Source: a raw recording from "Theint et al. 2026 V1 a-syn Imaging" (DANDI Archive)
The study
Lewy body dementias involve alpha-synuclein aggregates in cortical neurons and impaired visual perception. The authors injected primary visual cortex (V1) of Thy1-jRGECO1a mice with alpha-synuclein pre-formed fibrils, which seed aggregates, or a control solution, then imaged awake mice through a cranial window over following months.

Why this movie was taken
It is one of many recordings of spontaneous or visually evoked activity; it was not chosen for what it shows and may be uneventful. Awake, head-fixed mouse, upper layers of V1, 6 months after injection; fibrils or control is not stated. Two-photon imaging of jRGECO1a, a red calcium indicator that brightens in neurons and their processes when they fire; it does not report aggregates. Left: fluorescence, fixed contrast. Right: same field, dF/F against each pixel's 30th percentile in this clip, 0% black to +60% white; faint flickering grain is photon noise. By protocol, gratings in one of 8 directions for 1 s, then 3 s gray; onsets and directions unknown. 150 frames, 0 to 59.6 s, 0.4 s each (4 raw frames averaged at 10 Hz), an excerpt; 1.1 µm pixels. Rigidly aligned; depth motion and bleaching uncorrected.

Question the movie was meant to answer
Does neuronal activity in this field change while gratings are shown, and if so where and when?

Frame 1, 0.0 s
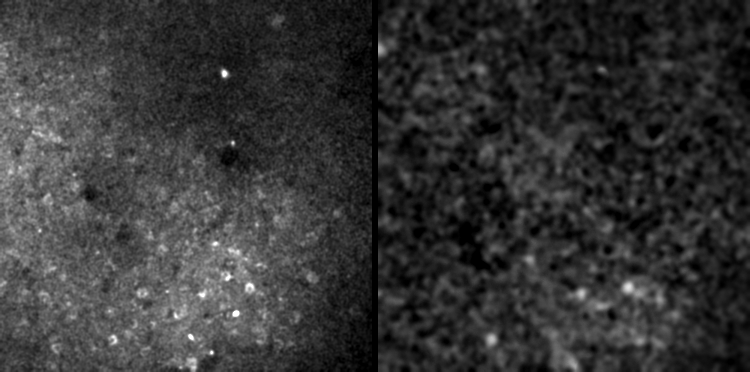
Pyramidal neurons in the upper layers of V1 carry jRGECO1a here, driven by the Thy1 promoter. When one fires, calcium enters through voltage-gated channels, binds the sensor and brightens the cell within a fraction of a second. In other Thy1-jRGECO1a mice the signal halves in about 0.11 to 0.18 s after a grating response (PMC6181368), so a brief burst can be mostly gone one 0.4 s frame later. In healthy mouse V1, many such cells prefer particular grating directions, while neuropil, the mesh of dendrites and axons between them, reports pooled local activity. The recording can test whether gratings recruit these cells above their spontaneous firing, though neither onsets nor fibril treatment is known.

Many somata appear as rings because the sensor stays in the cytoplasm and leaves the nucleus dark. They crowd the lower half, while the upper right is dim, probably from an overlying vessel or sparse expression. Round dark gaps are probably vessels in cross-section. A few solidly bright spots may be autofluorescent deposits, filled cells, or sensor trapped in lysosomes, where jRGECO1a is known to accumulate (PMC4846379).

A few somata in the lower cluster stand above baseline, over neuropil raised by about 10% across the field. Most somata are quiet. One frame cannot tell whether a grating caused any of it.

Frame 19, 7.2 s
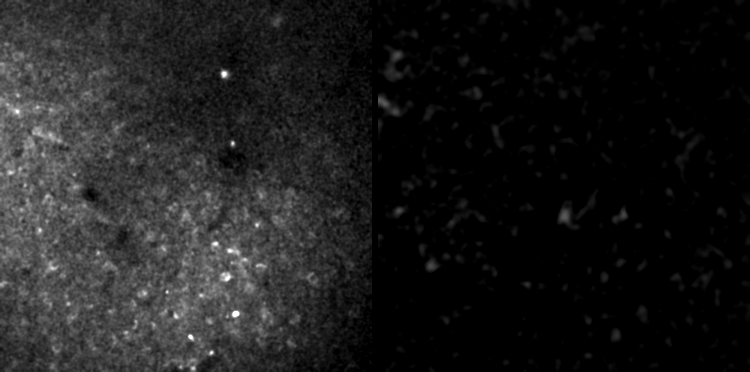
Small, changing sets of pyramidal neurons fire briefly while most stay quiet. One lower-left cluster cell stays active to 0.8 s, and a different scatter joins it by 1.2 s. At 2.4 to 2.8 s two adjacent somata right of the main cluster brighten strongly, then are nearly gone by 3.2 s, as a short burst read by this fast sensor should be. Their synchrony suggests shared input, possibly a grating both prefer, though spontaneous co-firing would look the same. Cluster cells follow from 4.0 to 5.2 s, and a left-side soma brightens during a field-wide rise of about 16% at 5.6 s.

At 6.4 s a soma at the bottom of the cluster, one right of the central vessel gap and one on the left rise together. By 6.8 s the left one is very bright, 4 s after the 2.8 s pair, which matches the grating cycle but is only one interval.

The neuropil falls below its usual level by 3.2 s in part of the field and across it at 7.2 s, each time just after such firing. Ring-shaped somata keep their outlines at 7.2 s and the solid bright spots barely change, so this is probably a real, brief lull in pooled activity and not a large shift out of focus.

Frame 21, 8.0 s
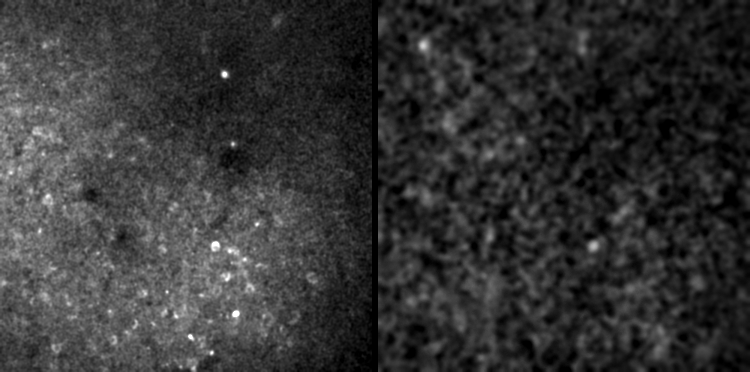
Pooled activity recovers across V1 after the 7.2 s lull. The neuropil is still low at 7.6 s and rises by roughly 10% within one frame, about equally in every part of the field. Somata keep their ring outlines throughout, so the layer probably stays near its usual depth and the rise mostly reports calcium in dendrites and axons. Its uniformity suggests a shared drive, such as arousal, movement or a return of activity after a stimulus, but the frames do not say which.

Against this background one pyramidal neuron at the upper edge of the bright cluster is clearly above its own baseline, more than the neuropil around it, so it has probably just fired. A soma at the upper left, raised at 7.6 s and stronger at 8.0 s, is probably active too, and a soma in the dim upper region is raised at 7.6 s.

None of these cells belonged to the 2.4 to 2.8 or 6.4 to 6.8 s groups. Nothing here identifies a grating response.

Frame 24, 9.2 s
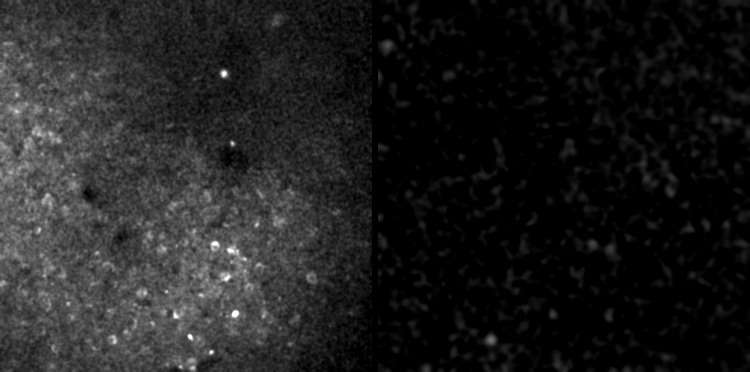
The pooled neuropil signal ebbs from 8.0 s and is back near or just below baseline by 9.2 s. A brief wave of activity in dendrites and axons explains this readily, since the sensor in this mouse line follows a fall in firing within a fraction of a second. The bright spots and ring outlines hold steady meanwhile, and the vessel gap's contrast with its surroundings stays within its usual range, so nothing points to renewed depth movement.

Against this falling background, single pyramidal neurons brighten in turn. The cell at the cluster's upper edge and the upper-left spot fade after 8.0 s, as brief spike bursts would. A soma in the dim upper region peaks at 8.4 s, one right of the central vessel gap at 8.8 s, and a lower-left ring-shaped soma stands out at 9.2 s. Their staggered timing looks more like sparse, independent firing than a shared grating response.

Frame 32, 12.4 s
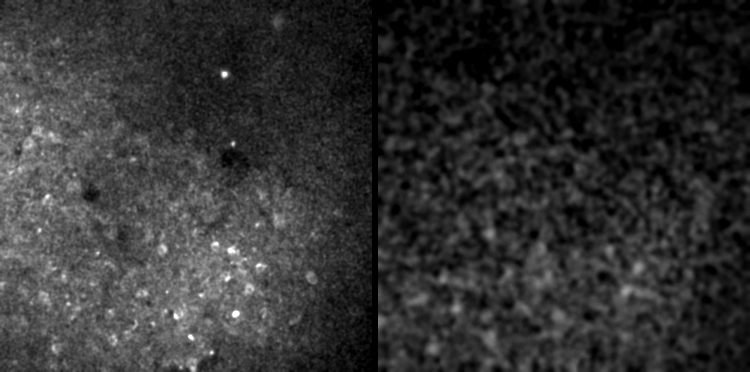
A small group of pyramidal neurons fires together, and the whole field then falls to its deepest lull so far. An upper-left soma stands out at 9.6 to 10.0 s. At 10.4 s a lower-left soma joins, and by 10.8 s three neighbouring left-side somata, one right of the main cluster and one at the right edge are above baseline. One left-side cell is the same soma that was very bright at 6.8 s, and the cell right of the cluster, beside a steady ring, had also risen at 2.0 and 6.4 s. Groups at 2.4 to 2.8, 6.4 to 6.8 and 10.4 to 10.8 s are 4 s apart, as the grating cycle would be, so a visual drive is a serious candidate.

The group is lost by 11.2 s, which this fast sensor allows once spiking stops. By 11.6 s fluorescence is about 11% below its usual low level everywhere, while rings keep their shape and the solid bright spots change little, so pooled activity has probably dropped. It rebounds by 12.4 s, most in the soma-rich lower half, with different cells active. An activity dip after each group and a later recovery would fit suppression following a stimulus, but the cause is a guess.

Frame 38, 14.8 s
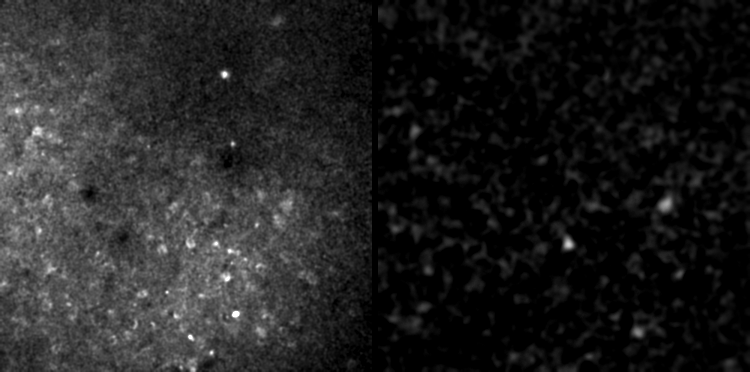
The pooled signal peaks at 12.8 s, about 16% above baseline, and most of it is lost by 13.2 s, a speed the sensor in this mouse line permits. The solid bright spots rise far less, so calcium in neuropil and somata probably carries the change. During it the neuron at the cluster's upper edge fires repeatedly, at 12.8 and 13.6 to 14.0 s, and a left-side soma stays raised until 13.6 s.

The clearest firing comes as the field quietens. A lower-right soma and one in the lower-right corner rise at 14.0 s. At 14.4 s a soma right of and above the cluster jumps; it is the upper cell of the pair seen at 2.4 s, twelve seconds or three cycles earlier. One beside the cluster's upper edge rises with it and strengthens by 14.8 s, while the cell beside the right-side ring is raised again at 14.4 s.

This is the fourth group spaced by about 4 s, after 2.4 to 2.8, 6.4 to 6.8 and 10.4 to 10.8 s, and some cells recur between groups. That makes a grating response likely, though onsets are unknown.

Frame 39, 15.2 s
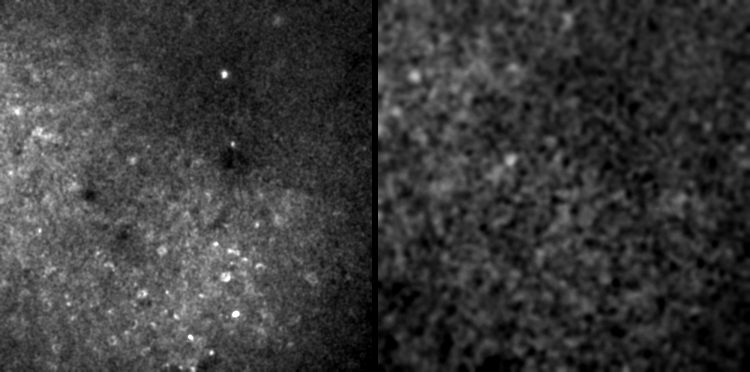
Pooled activity rises across V1 within one frame, probably as neuropil re-engages after the quieter moment at 14.8 s. The gain is about 15% in the upper half and 9% in the lower, while the solid bright spots gain about 4%, so most of it is calcium signal and not brighter illumination. Somatic outlines and the contrast of the vessel gaps stay within their usual range, so no depth shift is needed.

The two somata that stood out at 14.8 s, beside the cluster's upper edge and to its upper right, are already lost. In this fast sensor that is what the end of a spike burst looks like, so their firing probably stopped within about half a second.

A soma left of the central vessel gap and a spot at the upper left exceed their surroundings and have probably just fired. This rise lacks the cells of the 14.4 s group and is weighted to the upper left, so it looks like recovery or spontaneous activity and not another grating response.

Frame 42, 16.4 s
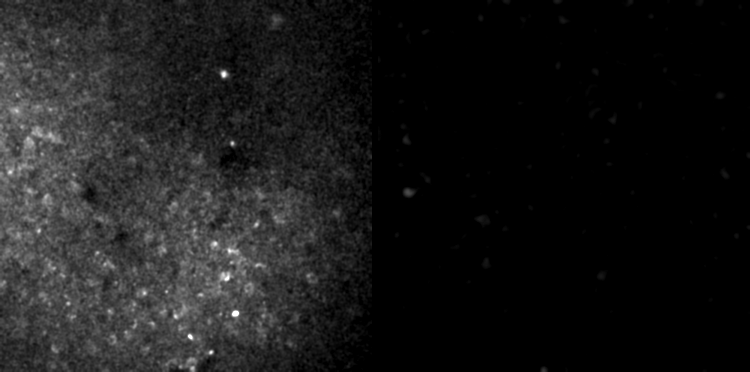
Pooled activity sinks into another lull. The signal falls in steps from 15.2 s and by 16.4 s lies about 9% below its usual low level across the whole field. Rings keep their shape and the solid bright spots lose only about half as much, so this is probably a real drop in neuropil and somatic calcium and not a large displacement. Similar dips came at 3.2, 7.2 and 11.6 s, each following one of the groups spaced by 4 s, and this one follows the 14.4 to 14.8 s group. Stimulus-evoked suppression or its aftermath could produce that, but its cellular cause is not visible.

Before the lull, a few pyramidal neurons fire. A ring-shaped soma at the lower right of the bright cluster brightens at 15.6 s and still stands out at 16.0 s as its surroundings darken. A lower-left soma rises at 15.6 s more weakly, and the upper-left spot fades through 16.0 s. The soma beside the central vessel gap is lost by 15.6 s, as after a short burst.

One left-side soma exceeds baseline at 16.4 s, the same cell that was raised at 3.2 to 4.0 s, and is probably firing.

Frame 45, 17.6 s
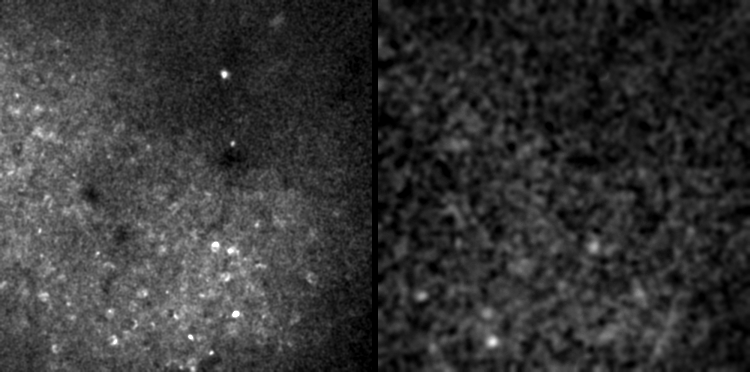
Pooled activity climbs back over three frames, first toward the lower right and then across the field, with bright spots nearly unchanged and rings holding their shape. Recovering neuropil activity explains this better than a plane coming back into focus. Thin streaks at 17.6 s are probably active processes.

The most convincing firing is in a ring-shaped soma near the lower left: it is above baseline at 16.8 s and strengthens through 17.6 s, ahead of its surroundings. This cell was also active through much of 0 to 1.6 s and 4.0 to 5.2 s, so it tends to fire while the field is recovering or high. A cell farther left stands out at 17.2 s, and other lower-left somata and the neuron at the cluster's upper edge at 17.6 s. The left-side soma seen at 16.4 s is lost by 16.8 s, as after a brief burst.

None of these cells belongs to the groups spaced by 4 s. They look like a second population, active between those groups and perhaps held down during them.

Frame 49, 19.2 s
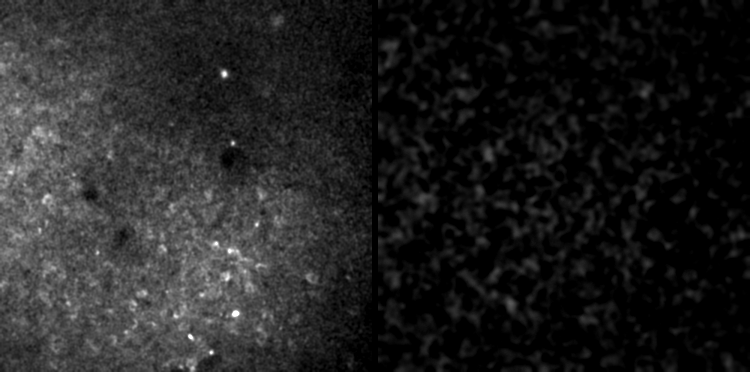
Several widely separated pyramidal neurons fire together in the next expected slot, so a grating response is now the best explanation. The cell beside the right-side ring rises first, at 18.0 s. At 18.4 s a soma right of and below the central vessel gap jumps above baseline, with rises in others, including two on the upper left and one at the bottom of the cluster. By 18.8 s the first soma and one upper-left soma are bright in raw fluorescence too, and further left-side cells have joined, while the field-wide signal falls.

This is the fifth group at 4 s spacing, after 2.4 to 2.8, 6.4 to 6.8, 10.4 to 10.8 and 14.4 to 14.8 s. Three of its cells, the one by the central vessel gap, the one at the bottom of the cluster and a left-side soma, were also active at 6.4 to 6.8 s, so the members are not random. Different cells at different slots would fit different grating directions.

By 19.2 s all are lost and the field is back to baseline, with rings intact. The sensor is fast enough for that, so the spiking probably just stopped.

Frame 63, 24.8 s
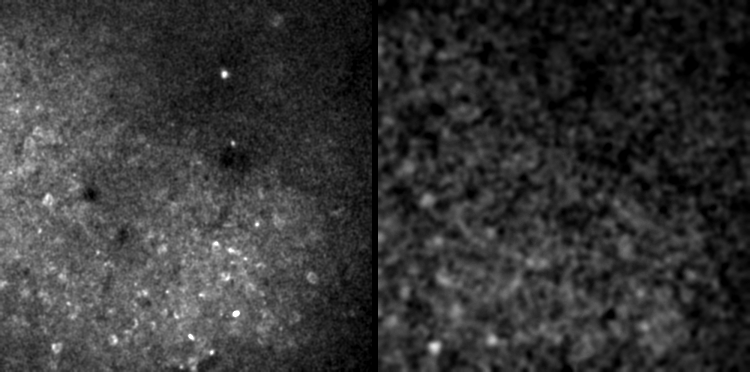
One small set of pyramidal neurons answers in the expected 4 s slot, and another fires between slots. At 22.0 s the cell beside the right-side ring rises, as it did at 2.0, 6.4, 10.0, 14.4 and 18.0 s. Its near-regular return makes it a neuron driven at each cycle and not one drifting into focus. At 22.4 to 22.8 s several somata, mostly on the left plus one below and left of the central vessel gap, stand out as the field falls; two of the left-side cells were also active at 10.4 to 10.8 s. Sparse excitation thus coincides with a loss of pooled signal that is deeper in the soma-rich lower half. Inhibition recruited by the stimulus could cause this, but that is a guess.

Outside the slot, a lower-left soma is bright at 20.8 to 21.2 s, lost by 21.6 s and active again at 24.8 s beside a second cell. A ring-shaped soma on the left brightens strongly by 24.0 s and weakens by 24.8 s, and one at the lower left peaks at 24.4 s. These cells favour the recovering phase, so spontaneous or gray-period firing also contributes.

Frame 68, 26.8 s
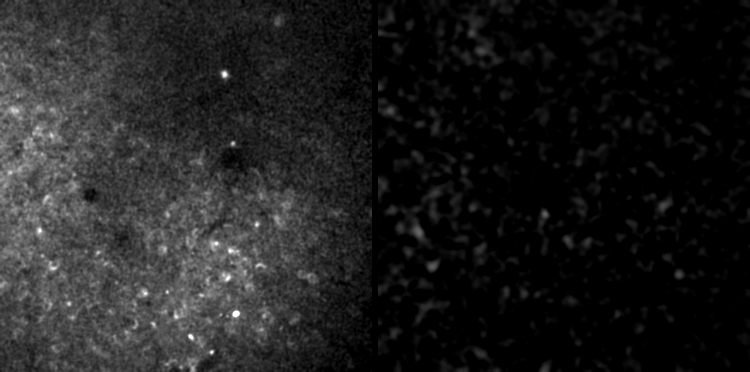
A few pyramidal neurons fire in the next 4 s slot, and the field then dips again. First, the lower-left soma active at 24.8 s stays bright at 25.2 s and is lost by 25.6 s, as this fast sensor allows, while its neighbour remains faintly visible. At 25.6 s the neuropil and a soma at the lower right rise together for one frame, probably brief local activation.

At 26.0 s the cell beside the right-side ring rises on schedule. At 26.4 s a soma left of the cluster's upper edge jumps above baseline, with a weak rise in a cell on the right at the position of the upper member of the 2.4 s pair. Both were active at 14.4 s, twelve seconds earlier. The cycle is therefore kept, although this slot recruits few cells, as a direction that few neurons here prefer would.

By 26.8 s the pooled signal has dropped just below baseline nearly everywhere with ring outlines intact, which again favours a lull in activity following the response over displacement.

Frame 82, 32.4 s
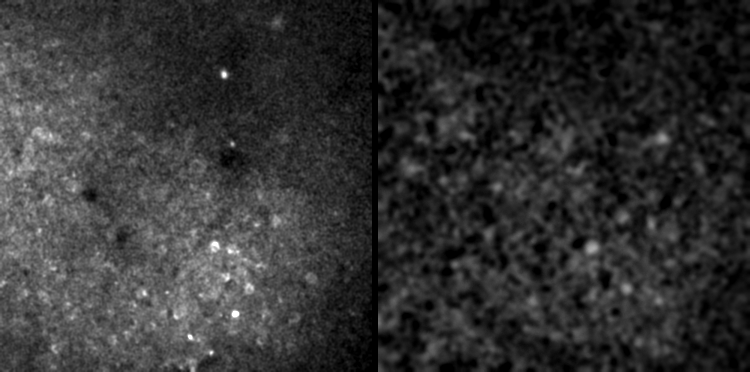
Pooled activity bottoms out at 27.2 to 27.6 s, about 8% below baseline with somatic rings intact, and is back by 28.0 s. During the lull one left-side soma begins to fire; it stays bright through 28.8 s, which given the sensor's speed implies sustained or repeated spiking. A lower-left ring-shaped soma joins from 28.0 s and is weaker at 29.6 s. Both fired between groups before.

The next slot arrives on time. The cell beside the right-side ring rises at 30.0 s, and by 30.4 s two upper-left somata and one in the right of the cluster stand out. At 30.8 s left-side cells and the one right of and below the central vessel gap are raised. Several of these cells also fired at 18.4 to 18.8 s, three cycles earlier, which strengthens the case that gratings choose the members.

Two adjacent somata at the bottom of the cluster then fire strongly at 31.2 s, and two upper-left cells at 31.6 s, so late or spontaneous firing follows. At 32.4 s the cluster's upper-edge neuron brightens more than the rising neuropil around it, so it has probably fired.

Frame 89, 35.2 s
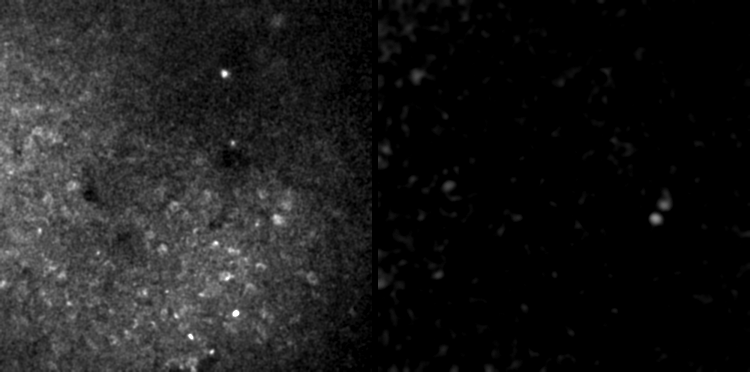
The largest group of the recording so far fires on the 4 s schedule, and it repeats an earlier one. The population is fairly quiet from 32.8 to 33.6 s. At 34.4 to 34.8 s two adjacent somata right of the cluster become very bright in raw fluorescence and dF/F, with a pair between the vessel gaps and the cluster and several left-side cells, about twenty active sites in all. The neuropil rises with them, by about 16% at 34.4 s, while the solid bright spots hardly change, so the rise is calcium and not refocusing. The upper cell of the right pair strengthens by 34.8 s while most left-side cells fade.

The right pair sits exactly where two cells fired at 2.4 to 2.8 s, and a few weaker partners match too. The gap is 32 s, or eight cycles, which is what neurons preferring one direction would show if the eight gratings run in a fixed order.

At 35.2 s the field drops below baseline with rings intact, yet the right pair remains faintly raised, suggesting that these cells fire a little longer than the rest.

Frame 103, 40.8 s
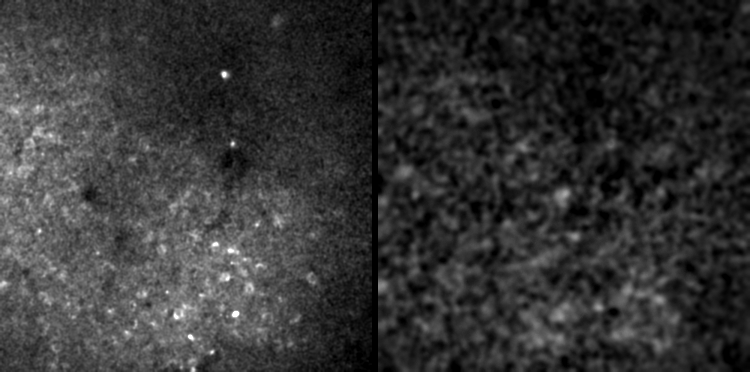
The right-hand pair of neurons winds down slowly: at 35.2 s the lower soma is the brighter one, and at 36.0 s it is still faintly raised after the upper has nearly faded. The sensor alone would clear faster, so the lower cell probably keeps spiking at a low rate. In the recovery that follows, the cluster's upper-edge neuron brightens strongly at 36.0 to 36.4 s, and a lower-cluster soma with a faint halo, possibly its proximal dendrites, at 37.2 s. Both fall off the 4 s slot, where such cluster cells usually fire.

After near-total quiet at 38.0 s, a left-side soma, one right of the central vessel gap and the cell beside the right-side ring rise at 38.8 s. The set is small, but these are cells that were raised at 6.4 to 6.8 s, 32 s or eight cycles earlier. It is thus the second slot to repeat its own members after one full round of eight.

By 40.8 s the pooled signal rises, most in the soma-rich lower half. A steadily bright spot there does not share the rise, and rings are unchanged, so neuropil activation is the likely cause.

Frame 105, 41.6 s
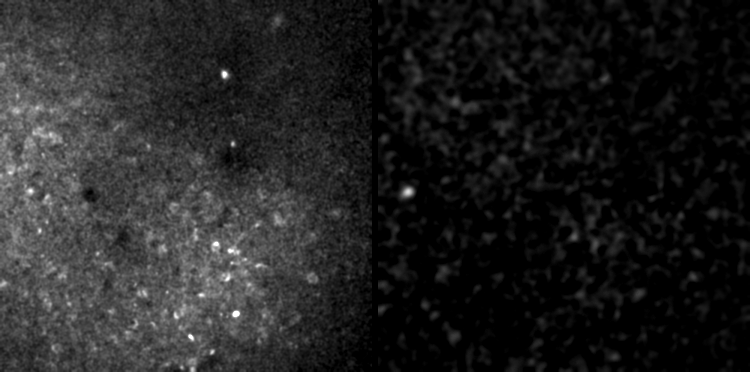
Several pyramidal neurons fire between slots as the pooled signal of 40.8 s fades. At 41.2 s the cluster's upper-edge neuron brightens strongly in raw fluorescence and dF/F, with weaker rises in a lower cluster soma and two cells to the right. Calcium entry explains these local gains.

By 41.6 s the neuropil has returned to baseline. Rings and vessel contrast are unchanged, and the sensor is fast enough to follow such a fall, so pooled firing has probably dropped and neuropil activation remains the best account of the 40.8 s rise.

One left-side soma now stands out sharply in raw fluorescence and dF/F. The same cell was raised at 3.2 to 4.0 and 16.4 s, at no fixed point in the 4 s cycle, so it has probably fired spontaneously. The next slot is expected from about 42.0 s; if the gratings repeat every eight cycles, the cells active at 10.4 to 10.8 s should return in it.

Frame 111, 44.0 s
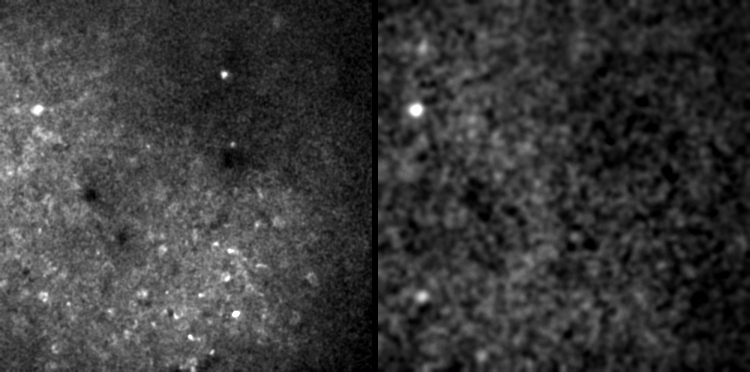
Separated pyramidal neurons fire together in the expected slot, and they include the expected cells. The neuron beside the right-side ring rises at 42.0 s. At 42.4 to 42.8 s a left-side soma, just below the one active at 41.6 s, brightens in raw fluorescence and dF/F, as does a cell at the right edge; both were active at 10.4 to 10.8 s, eight cycles earlier. Weaker rises join in the lower left, upper left and bottom of the cluster. Timing and membership were both predicted, so direction-selective responses to gratings in a fixed order are now well supported.

All are lost by 43.2 s, when the field is at baseline and rings are unchanged; brief spiking and a fast sensor explain that. The 41.6 s left-side soma lasts one frame, consistent with a short burst.

At 44.0 s, outside the slot, an upper-left soma jumps very brightly, with a weaker lower-left one. The left-weighted field rise around them is probably neuropil recovering after the response, as in earlier cycles.

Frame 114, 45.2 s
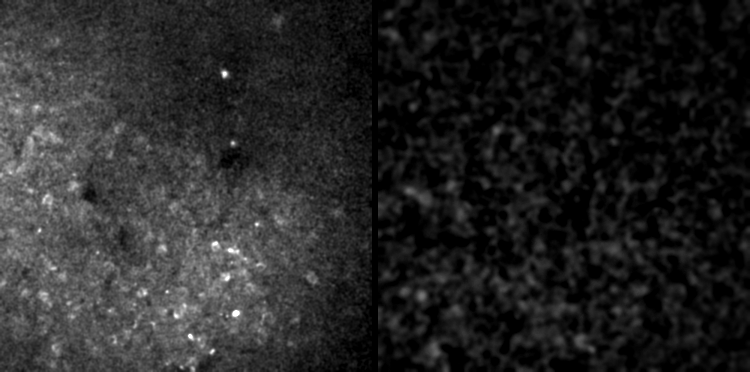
A scattered group of pyramidal neurons fires midway between grating-linked slots. At 44.4 s a soma beside the left vessel gap jumps in raw fluorescence and dF/F, as more weakly do a cell just left of the cluster, one along its upper edge and one deeper inside. These belong to the set that tends to fire while the field is high, not to the set active near 42.4 s. Spontaneous co-firing, or release from whatever lowers activity around each response, could produce it. Co-activity alone is therefore no proof of a grating response; recurrence at a fixed time is what separates the two.

The upper-left soma from 44.0 s fades over several frames, still faint at 44.8 s and nearly gone by 45.2 s, slower than the sensor alone, so its spiking probably tapers off. The left-gap soma also leaves a weak remnant.

The cluster cells are lost by 44.8 s as the pooled signal falls from about 13% to 5% above baseline, with rings intact. The lower-left soma, lost at 44.4 s, is faintly raised again at 45.2 s.

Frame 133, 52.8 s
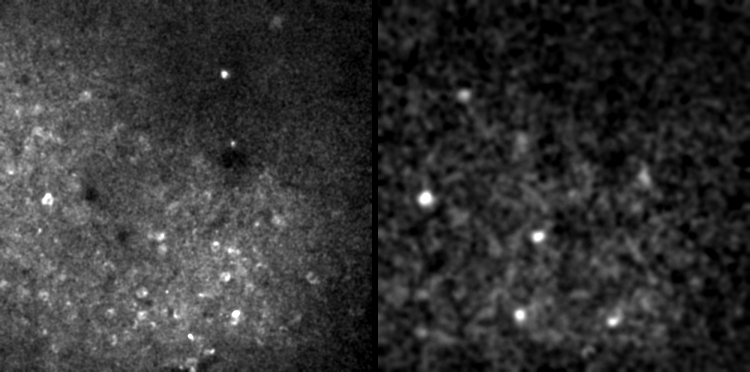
Two more grating slots pass, each with its own earlier cells, and then a different group fires off schedule. At 46.0 to 46.4 s a lower-right soma, one in the lower-right corner, the cell beside the right-side ring, one upper right of the cluster and one beside the cluster's upper edge rise in turn. All were active at 14.0 to 14.8 s, 32 s or eight cycles before. At 50.8 s a small group, led by the soma right of and below the central vessel gap, stands out on a dark field; that soma led the 18.4 s group. After each slot the pooled signal sinks about 12% below baseline, at 47.6 and 51.6 s, with rings intact.

At 52.8 s five widely separated neurons fire together, among the brightest co-active groups so far. One left of the cluster's upper edge begins at 52.4 s, and a left-side soma, two at the bottom of the cluster and a weaker upper-left cell join. This lies between slots, as the field recovers from the 51.6 s lull, so it is probably spontaneous or rebound firing and not a response to a grating.

